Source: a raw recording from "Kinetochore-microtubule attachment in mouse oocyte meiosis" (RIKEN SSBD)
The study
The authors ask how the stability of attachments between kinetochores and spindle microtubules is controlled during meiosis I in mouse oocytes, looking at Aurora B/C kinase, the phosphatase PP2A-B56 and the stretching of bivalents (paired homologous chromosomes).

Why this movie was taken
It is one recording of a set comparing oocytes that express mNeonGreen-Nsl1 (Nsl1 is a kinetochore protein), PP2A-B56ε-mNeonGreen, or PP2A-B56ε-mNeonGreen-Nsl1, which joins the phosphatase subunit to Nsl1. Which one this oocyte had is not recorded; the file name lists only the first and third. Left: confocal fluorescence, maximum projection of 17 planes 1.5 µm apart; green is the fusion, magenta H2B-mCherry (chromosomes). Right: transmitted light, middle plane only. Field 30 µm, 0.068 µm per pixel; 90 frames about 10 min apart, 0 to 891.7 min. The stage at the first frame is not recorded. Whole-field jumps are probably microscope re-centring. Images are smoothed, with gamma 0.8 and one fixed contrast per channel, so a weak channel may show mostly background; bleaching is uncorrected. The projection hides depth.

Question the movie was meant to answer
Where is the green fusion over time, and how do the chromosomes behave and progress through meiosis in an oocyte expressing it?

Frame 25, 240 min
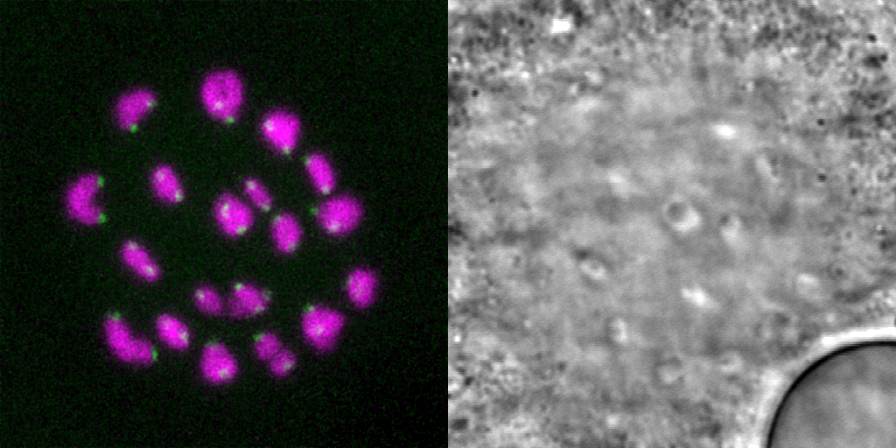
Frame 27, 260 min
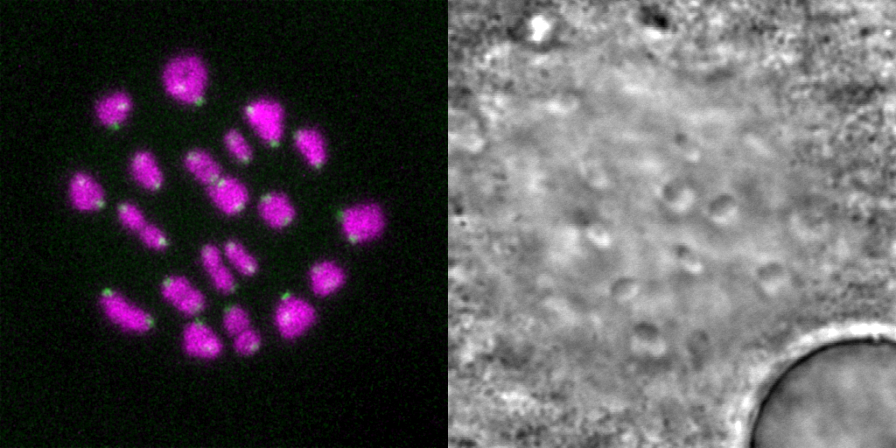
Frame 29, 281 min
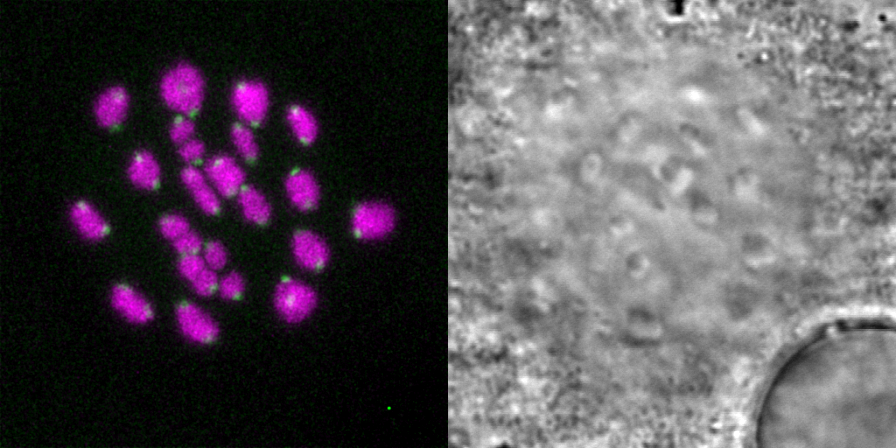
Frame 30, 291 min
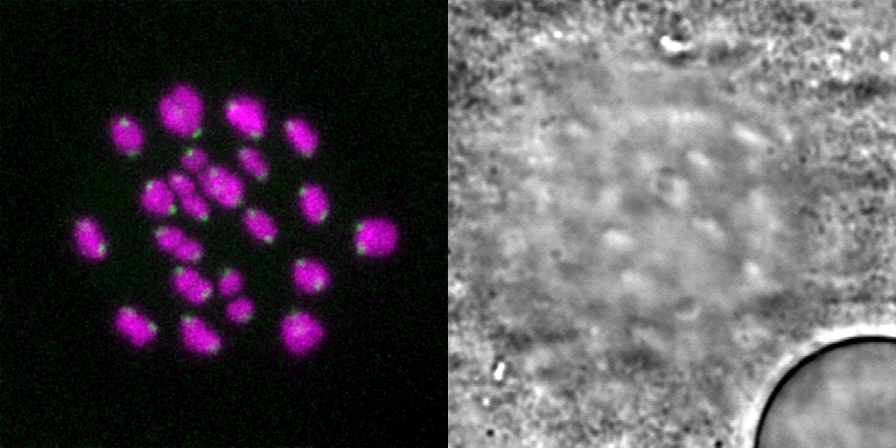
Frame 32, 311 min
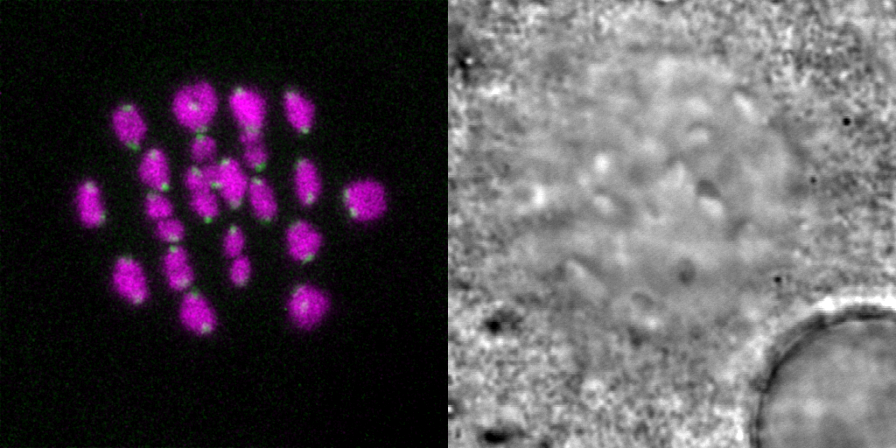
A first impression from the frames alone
One small pair stays split for hours without parting, and may supply the leading anaphase chromosome. Seen: a lower-rim bivalent is two-lobed at 220-240 min and alternates between compact and two-lobed. From 281 min it shows two small bodies with a gap, about 2.0-2.5 µm between centres. Two such bodies are visible again, about 2 µm apart, at 381-401 min. At 431 min one chromosome lies well beyond the others at the pole this pair was nearest. Inference: the identity is a best match between 10 min frames, and at 351 min only one body is clear. Bounded separation fits a thin chromatin or distal-chiasma link. Two univalents held near each other, or partial early loss of cohesin, also fit. If it already lacked a link, separating first would follow naturally.

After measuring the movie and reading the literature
One chromosome pair stays visibly split
In one mouse egg cell out of four filmed, the two halves of one smaller chromosome pair looked separate for over two hours yet stayed close together, and one of those halves is probably the chromosome seen far ahead of the rest as they moved apart.

Limits first. This is one pair in one of four movies. A link between its halves was not seen, and the tests that would settle it (original planes, cohesin or chromosome labels) cannot be run. The claim that it separated first is not supported by the frame before.

Homologous chromosomes in meiosis I are joined by crossovers and arm cohesion while the spindle pulls their kinetochores apart. Here one pair begins as a V-shaped or compact body, becomes two-lobed, and is two bodies in 14 of 14 frames from 281 to 411 min. Where the halves stand alone, each carries one kinetochore peak (8 of 8), whereas other small isolated bodies carry two (12 of 12). They are therefore halves of a bivalent, not two passing bivalents. Their outer dots lie a median 3.64 µm apart, against 2.38 and at most 3.13 µm in other isolated bivalents, and chromatin signal between them drops to 15-48% of the peaks. They stay within 23° of the common axis. The pair is smaller than most but not the smallest.

Bounded distance and alignment suggest a surviving thin or terminal link (inference). The bridge test is undecided: four of five frames show no excess over blur, one does, and a faint thread would be missed. Two univalents remain possible. A maximum projection can distort distances and hide a thread, but it does not create a gap in a solid body.

At 431 min a lone body lies far beyond the rest. Its signal share (1.43%) matches the lone half at 421 min (1.41%), and it lies in the same column. In that 10 min step its front moved 5.2 µm, against 0.7-1.4 µm for three lower neighbours and 2.1-3.3 µm for upper-side fronts. It is probably the pair's lower half. Yet at 421 min that half had not moved ahead of its neighbours, and other bivalents were lengthening too, so the lead appears within or after the general separation. Whether a weak link caused it is untested.

No clear split pair was seen in three other movies, two of them too crowded to judge, and no leader in two partly cropped anaphases. The fusion in this oocyte is unrecorded.

The source paper could not be opened; its abstract does not mention this. Sakakibara et al. (PMC4507009) already describe bivalents with no visible H2B in the middle that stay aligned for up to 233 min, with far larger stretching and later errors. What remains is a milder single example with a probable leading half: a new case of a known kind, of low to modest interest.

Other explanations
1. Two univalents held near each other, link already lost: about 20%. For: valley deep, link unseen. Against: outward single dots, bounded distance and alignment in 14 of 14 frames; published univalents oscillate independently, though 10 min sampling could miss brief motion.
2. Two unrelated bodies passing: under 2%. Against: one dot each, where intact bivalents carry two (8 of 8 against 12 of 12), and common origin.
3. Projection: viewing tilt can shorten other bivalents and exaggerate the distance contrast; it cannot make a gap inside one solid body. Depth overlap could hide or mimic a bridge. About 3% as the whole cause.
4. Leader is another chromosome: about 20%.
5. Drift or re-centring: does not explain the lead, since other chromosomes in the same frame did not move with it.
6. Effect of the expressed fusion: untestable, condition unrecorded.

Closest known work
PMC4507009 (opened, passages): Sakakibara et al. 2015, live mouse oocytes. Same: stretched bivalents with no detectable H2B-mCherry in the middle, whose kinetochore axis stays on the spindle axis for up to 233 min. It also cites weakly associated bivalents that segregate normally. Differs: hyperstretch there means over 12 µm, in aged oocytes, followed by independent oscillation and errors; here about 3.6 µm, age unknown, no oscillation seen.
PMC3816256 (opened, passages): Sgol2-deficient mouse oocytes with apparently terminalised chiasmata and larger stretching. Same: distally joined bivalents; differs: mutant population data.
PMC4755749 (not opened, abstract only): bivalents coming apart in human oocytes.
Left as new: only a milder single example, with a probable leading half at anaphase.

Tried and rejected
Bridge test in frames 29-33: valley was at or below the summed mirrored blur in 4 of 5 frames but above it in frame 33 (0.229 against 0.182), and above the single larger tail in 3 of 5 (31-33); an added bridge of amplitude 0.05 raises the valley only 0.036, so a faint bridge is neither shown nor excluded. The earlier run gave equality at frame 33, so the test depends on exact lobe positions. Meiosis II counting failed: bodies overlap. Length comparison across movies had too few isolated bodies.

